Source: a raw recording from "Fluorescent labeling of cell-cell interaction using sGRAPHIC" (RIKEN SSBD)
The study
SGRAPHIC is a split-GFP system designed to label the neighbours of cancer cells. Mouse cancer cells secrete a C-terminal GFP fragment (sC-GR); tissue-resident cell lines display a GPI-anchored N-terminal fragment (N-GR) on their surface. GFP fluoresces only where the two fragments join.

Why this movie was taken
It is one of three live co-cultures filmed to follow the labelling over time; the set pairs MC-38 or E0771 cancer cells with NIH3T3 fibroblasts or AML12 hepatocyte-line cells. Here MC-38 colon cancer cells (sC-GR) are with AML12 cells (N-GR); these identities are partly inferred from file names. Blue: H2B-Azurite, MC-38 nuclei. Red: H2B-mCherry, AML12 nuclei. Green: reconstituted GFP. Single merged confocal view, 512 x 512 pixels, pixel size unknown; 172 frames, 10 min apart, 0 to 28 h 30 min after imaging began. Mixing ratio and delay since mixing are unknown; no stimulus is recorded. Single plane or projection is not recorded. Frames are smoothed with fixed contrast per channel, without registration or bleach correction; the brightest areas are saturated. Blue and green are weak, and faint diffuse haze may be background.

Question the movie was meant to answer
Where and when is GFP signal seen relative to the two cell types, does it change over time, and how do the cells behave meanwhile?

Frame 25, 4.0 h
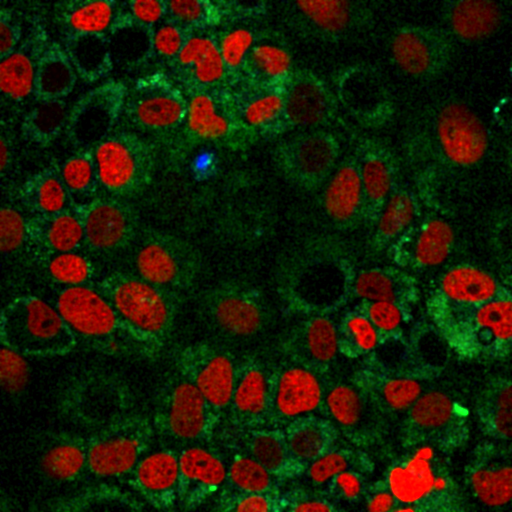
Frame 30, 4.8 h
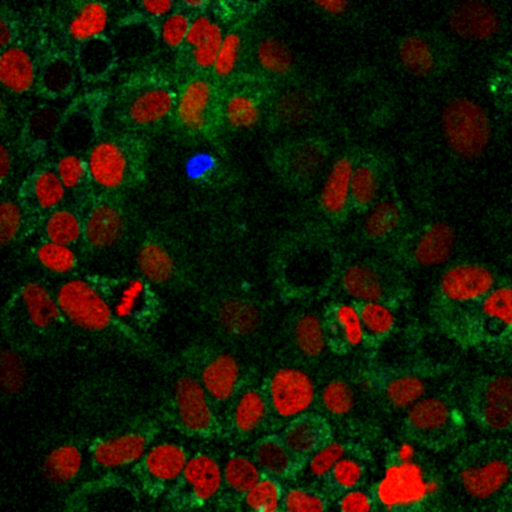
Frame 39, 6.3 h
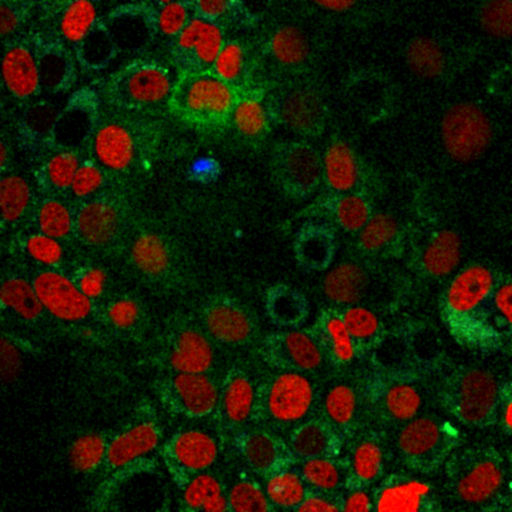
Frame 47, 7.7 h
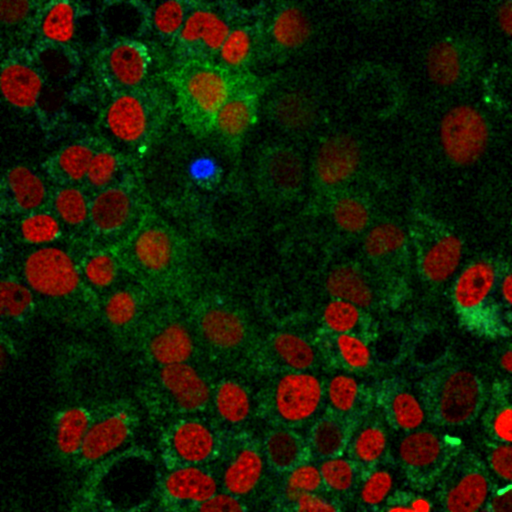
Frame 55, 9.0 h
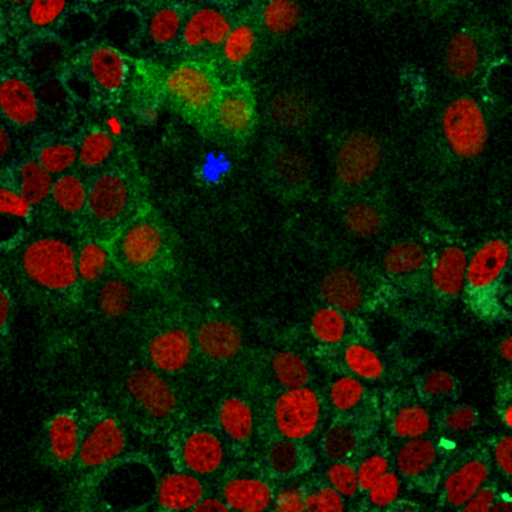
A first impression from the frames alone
Capture is selective: some AML12 cells as near to the MC-38 cell as the labelled ones stay unlabelled. Seen: the upper pair brightens first, then a cell across the gap to the lower left. Meanwhile the bright-mCherry cell to the left and the dim-mCherry cells to the right, at similar or shorter distance in this plane, show no comparable membrane signal. Known: a freely diffusing secreted ligand should reach equidistant cells about equally. Inference: AML12 cells probably differ in surface N-GR, or the fragment spreads directionally or by earlier touch. The unlabelled right-hand nuclei are dim, so they may lie at another height or be low expressors. If N-GR varies, absence of GFP does not mean absence of proximity, which matters for a neighbour-labelling tool.

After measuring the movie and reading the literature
Equally near cells are labelled unequally
Beside one cancer cell, one liver-line cell turned green while at least two others that were usually nearer did not; low expression of the label's receptor half probably explains the dim one, but not the bright one.

What could not be tested comes first: there is no N-GR staining, no purified fragment, no z-stack, no second movie, and only one MC-38 cell. The observation is seen; its cause is inferred.

One AML12 cell at the lower left of the gap (LL) gains reconstituted GFP from about frame 33. Two others, the bright-mCherry cell on the left and a dim one on the right, do not, although each was nearer to the MC-38 nucleus in the plane in about 70% of frames. AML12 organelles glow in green and blue, so green predicted from blue was removed. Above two standard deviations of distant cells: LL 35 of 40 frames, bright-left 1 of 39, dim-right 0 of 40. The upper pair should be dropped from the argument, because it was nearer than these two controls and its first cell overlapped the MC-38 nucleus early. The upper-left cell is weakly positive in 11 of 40 frames, so it is not a clean negative, and the two remaining cells were unlabelled or less certain.

Low N-GR is the best account of the dim cell. The parent construct couples H2B-mCherry to the N-terminal probe. Late in the movie, within 80 px, 5 of 6 mCherry-high track fragments are strongly green against 7 of 20 mCherry-low ones; a ring measure less open to neighbours gives 3 of 6 against 1 of 20. Fragments may repeat cells and the p values, 0.046 and 0.011, are uncorrected. Against it, 13 of 20 dim fragments are weakly positive, the effect fades beyond 80-110 px, where the early dim cell mostly lay, and an earlier correlation changed sign.

The bright-left cell has more mCherry than LL, so this account predicts the opposite. Height is possible, since a single section seems to be shown. But LL is no dimmer when its nucleus is sharp (36.2 in only 4 frames), while the bright-left cell is near zero in 38 sharp frames. Touch, accessible membrane or N-GR not reported by mCherry remain open.

Could processing have made it? Smoothing and fixed contrast apply to every cell alike, and gamma distorts size of differences, not their order. The Methods mention maximum projections; the appearance is of one section, but the record does not say. Either would hide height, so the distances are plane distances only and the true ones may differ. This is the main way the raw-data handling could mislead.

The source paper (PMC10697979) reports the need for N-GR and variable range; in the parts read it does not compare equidistant cells. What is left as new is one small example. Here, absence of GFP on a cell does not by itself show distance.

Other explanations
Section height explains the bright unlabelled cells (35%, lowered): labelled cells were mostly cut with hazy nuclei, Lbright and UL sharp, and P1 falls from 69.3 to 41.5 in sharper section. Against: LL is no dimmer in sharp section (36.2, 4 frames, against 21.4 hazy) while Lbright is 1.6 in 38 sharp frames; in 489 far measurements section sharpness does not predict residual green (rho 0.04), though far cells have little GFP to test.
Touch, directional delivery or membrane accessibility (25%): P1's early overlap and a GFP-positive process at frames 58-61; against, LL was never nearer than 91 px in frames 13-64 with no contact seen, and UL came to 48 px yet stayed weak.
N-GR variation that mCherry does not report (20%): untested, fits Lbright.
Unseen out-of-plane MC-38 cell near LL (10%): no blue seen, but the known one leaves the plane.
Autofluorescence, bleed-through or display artefact (<5% for LL against Lbright and Rdim). These rivals overlap and need not sum to one.

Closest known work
Nearest: PMC10697979 (opened): same tool and cells, need for N-GR, variable range; what is left is only the cell-by-cell example of unequal labelling at similar plane distance. 
PMC7468259, dGRAPHIC (opened, passages): NT probe with T2A-H2B-mCherry; contact, not secreted. 
PMC11261144, sLP-mCherry (opened, passages): label uptake depends on recipient type (CD206+ macrophages); different tool. 
PMC11549100, synthetic GFP morphogen (opened, passages): secreted GFP trapped by receivers' anchor; no such comparison in what was read. 
PMC11405414, PUFFFIN (opened, passages): secreted neighbour label; nothing matching returned.

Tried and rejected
Red segmentation lost dim nuclei; these were followed with a looser tracker (Rup is wrong before about frame 9). The MC-38 track was wrong before frame 19 and was corrected. GFP-mCherry correlation on red-segmented nuclei changed sign between bins and was replaced by hole detection. Raw green around Lbright and UL looks raised but is mostly explained by autofluorescence. Section sharpness tested in far nuclei and in the named cells: does not account for LL against Lbright. My first draft's 85% for low expression and 55-60% for height were lowered after the per-fragment count. Searches found no closer paper.

